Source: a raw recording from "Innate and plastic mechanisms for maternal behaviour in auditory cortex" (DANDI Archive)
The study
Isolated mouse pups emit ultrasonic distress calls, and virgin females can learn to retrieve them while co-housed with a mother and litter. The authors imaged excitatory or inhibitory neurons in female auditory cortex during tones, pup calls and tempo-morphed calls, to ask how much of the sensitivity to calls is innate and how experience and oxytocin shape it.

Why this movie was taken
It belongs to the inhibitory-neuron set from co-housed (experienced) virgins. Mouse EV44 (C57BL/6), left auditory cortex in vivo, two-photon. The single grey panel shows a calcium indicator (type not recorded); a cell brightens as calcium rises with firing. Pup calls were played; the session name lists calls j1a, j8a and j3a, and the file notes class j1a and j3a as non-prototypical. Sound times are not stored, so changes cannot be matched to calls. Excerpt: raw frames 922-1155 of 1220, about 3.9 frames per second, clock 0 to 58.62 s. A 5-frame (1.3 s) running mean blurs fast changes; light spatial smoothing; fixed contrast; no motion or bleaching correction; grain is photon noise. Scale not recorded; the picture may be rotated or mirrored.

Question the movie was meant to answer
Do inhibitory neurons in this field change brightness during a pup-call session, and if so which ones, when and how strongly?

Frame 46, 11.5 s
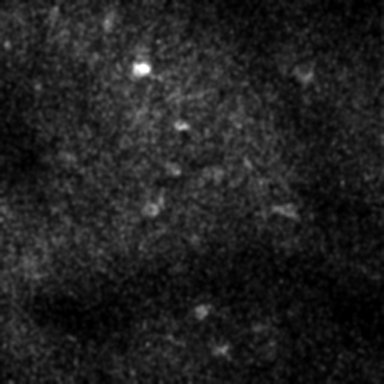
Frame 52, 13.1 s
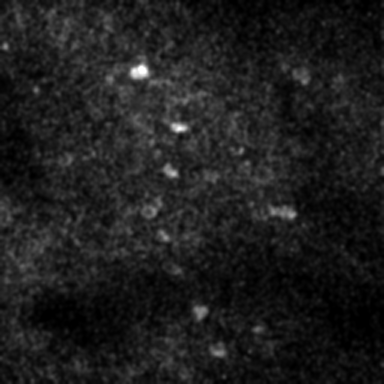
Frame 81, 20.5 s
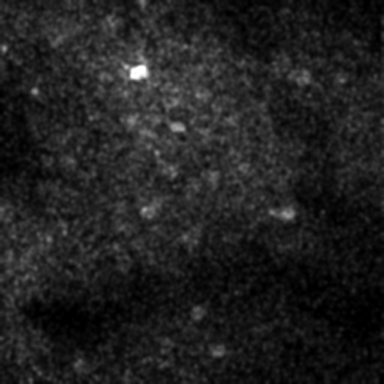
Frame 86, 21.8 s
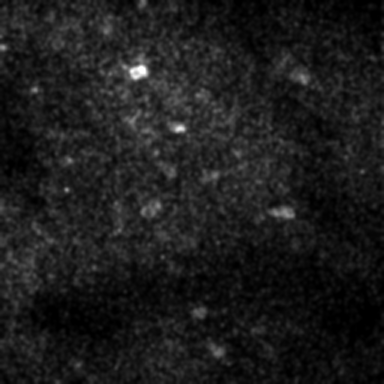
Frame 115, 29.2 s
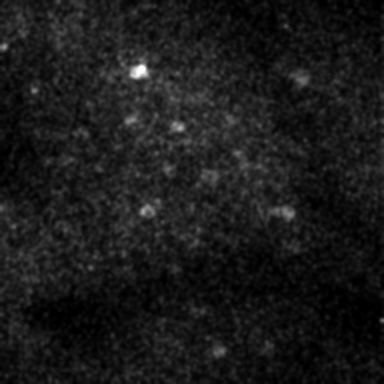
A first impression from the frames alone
One interneuron is dim around every mesh rise and brightens in the seconds after it. Seen: this soma is low at or just after each recurring mesh rise (about 11.5, 20.5, 30.7-32.5, 41.5 and 51.7-52.5 s) and brighter 1-5 s later (14.8, 22.3, 33.8, 42.5-45.3 and 53.5-56.6 s). That is five cycles out of five. The notes treated the 41.5 s and 52.5 s cases separately and found no fixed rebound because the delay varies. Stacked by cycle, the order repeats even though the latency does not. A local rise in the mesh would add light, so the soma's loss is not background leaking into it. Inference: the cell may be inhibited while its neighbourhood is driven, then fire on release, as an offset or disinhibited interneuron would. Caution: it also dips off-cycle (about 25, 36 and 47.6 s), so a spontaneously flickering cell could match by chance. The first cycle also overlaps the return slide.

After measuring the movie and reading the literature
One flickering interneuron dips near mesh rises, perhaps by chance
In one minute of film, one inhibitory brain cell dimmed within about 1.6 seconds of each of five ten-second brightenings of the surrounding nerve fibres, but it also dimmed seven times elsewhere, and after allowing for the number of cells examined the match is no better than chance.

First, what could not be tested. Call times are not stored, and only 230 of 1220 frames, already averaged over 1.3 s, are available. The full-session fold that the first reader asked for cannot be run. The verdict below is a likelihood, not proof.

The film shows inhibitory neurons in the auditory cortex of a pup-experienced mouse. The fibre mesh brightens every 10.2 s. One soma has a trough within 1.6 s of all five rises, and lies below its flanks in 5 of 5 even in the raw trace. So the first reader saw something that is in the pixels. The strict wording is too strong: at 30.7 s the cell was not dim at the rise, and after the 20.7 s rise its mean over 1-5 s was lower, not higher. 'Brighter afterwards' holds in 4 of 5. There are seven off-cycle troughs.

The argument from repetition is weak. A later maximum above an earlier minimum occurs at 94% of all moments in this trace and in every run of smoothed noise, so the averaging plus the rule would produce it. A symmetrical contrast is borderline alone (p 0.05-0.06; 0.11 raw against surrogates), and falls to 0.55-0.81 when corrected for 13 cells.

Several measurements favour the claim. The phase is nearly the best possible, and five flank dips arise in only 3-5% of surrogates, though without correction for cells. Corrected power is 65-70% for a 40% dip and 16-24% for a 0.25 log dip, so a modest real suppression would usually be missed. Hence 'cannot tell'.

Image effects are partly excluded. Clipping affects 42 frames, mostly cycles 1 and 2, and makes peaks too low, not troughs. Subtracting the brightening surround doubles the effect or more, but does not create it. Field similarity is slightly lower at later rises than before them, so a small focus slip remains possible. The first cycle overlaps a return slide.

The cell is absent from the other EV44 fields, and 0 of 30 somata in two movies behaved alike. In this field, 5 of 15 spots brighten with the mesh, the opposite pattern.

Inference: most likely one flickering interneuron whose pauses fell near five rises (about 72%). A real suppressed-then-released response (16-18%) would be a known kind: inhibition followed by offset firing is described in PMC13725235, there only in electrophysiology. Its cause, inhibition or otherwise, was not tested. The source paper could not be opened.

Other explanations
1. Real suppression then recovery or offset firing: about 18%. For: 5 of 5 flank dips even in the raw trace, zero-lag soma-mesh correlation about -0.35 with a positive lobe of about +0.2 at 3-4 s. Against: one cycle reversed, one not dim at the rise, delays of 1.5-5 s, no survival of correction.
2. Surround over-subtraction: a contributor. The contrast grows from +0.11 (none) to +0.33 (full); the raw 5/5 dips show it is not the whole.
3. Focus or motion: about 8%, not excluded. Similarity of the rest of the field to its mean image is slightly lower at the rise than before it in 4 of 4 later cycles (e.g. 0.792 against 0.815) and correlates with the soma at r = 0.28. The mesh change alone could lower it, and the brightest cell does not dip. Cycle 1 overlaps the return slide.
4. Display clipping: present in 42 frames. It flattens peaks in cycles 1-2 but cannot make troughs.
5. The 1.3 s mean: it blurs onset by about 0.6 s and, with the max-after-min rule, produces 5/5 from noise; it cannot create seconds-long dips in the raw signal.

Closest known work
Nearest opened: PMC13725235 (passages), offset responses in mouse auditory structures. Same: sustained inhibition followed by an excitatory offset response is a recognised class. Differs: in that paper it was detected only in electrophysiology, not calcium imaging; the passages read do not concern interneurons or pup calls. Left as new if real: a single calcium-imaged inhibitory neuron in a pup-call session, with variable delay.
PMC4460767 (opened, passages): VIP and PV interneuron responses; notes SOM cells may matter when inactivated; no dip-rebound in the passages read.
PMC5830453 (opened): pup-call coding; only a Methods passage matched; nothing similar.
PMC9525174 (not opened, abstract): offset responses, history and cell types.
PMC3403242 (not opened, abstract): plasticity of pup-call-evoked inhibition in mothers.

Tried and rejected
- Surround factors 0, 0.5, 0.7, 1; log and linear; cycle 1 dropped: shift p 0.05-0.10. Leave-one-out contrast stays positive, 0.16-0.30.
- Random frames: contrast p = 0.03, dip p = 0.02, in favour of the claim, but they ignore autocorrelation and cell selection.
- Spectrum-matched surrogates, correction over 13 cells, injected dips.
- My first draft said the cell seldom clipped; a check showed 42 clipped frames, so that is withdrawn. It also quoted 89% power without correction; corrected power is 65-70%.
- Opposite result in the same field: 5 of 15 automatically found spots brighten at the rise (shift p >= 0.95), so the test can find locking.
- One hand-picked cell gave NaN; rerun with a floor in a check.

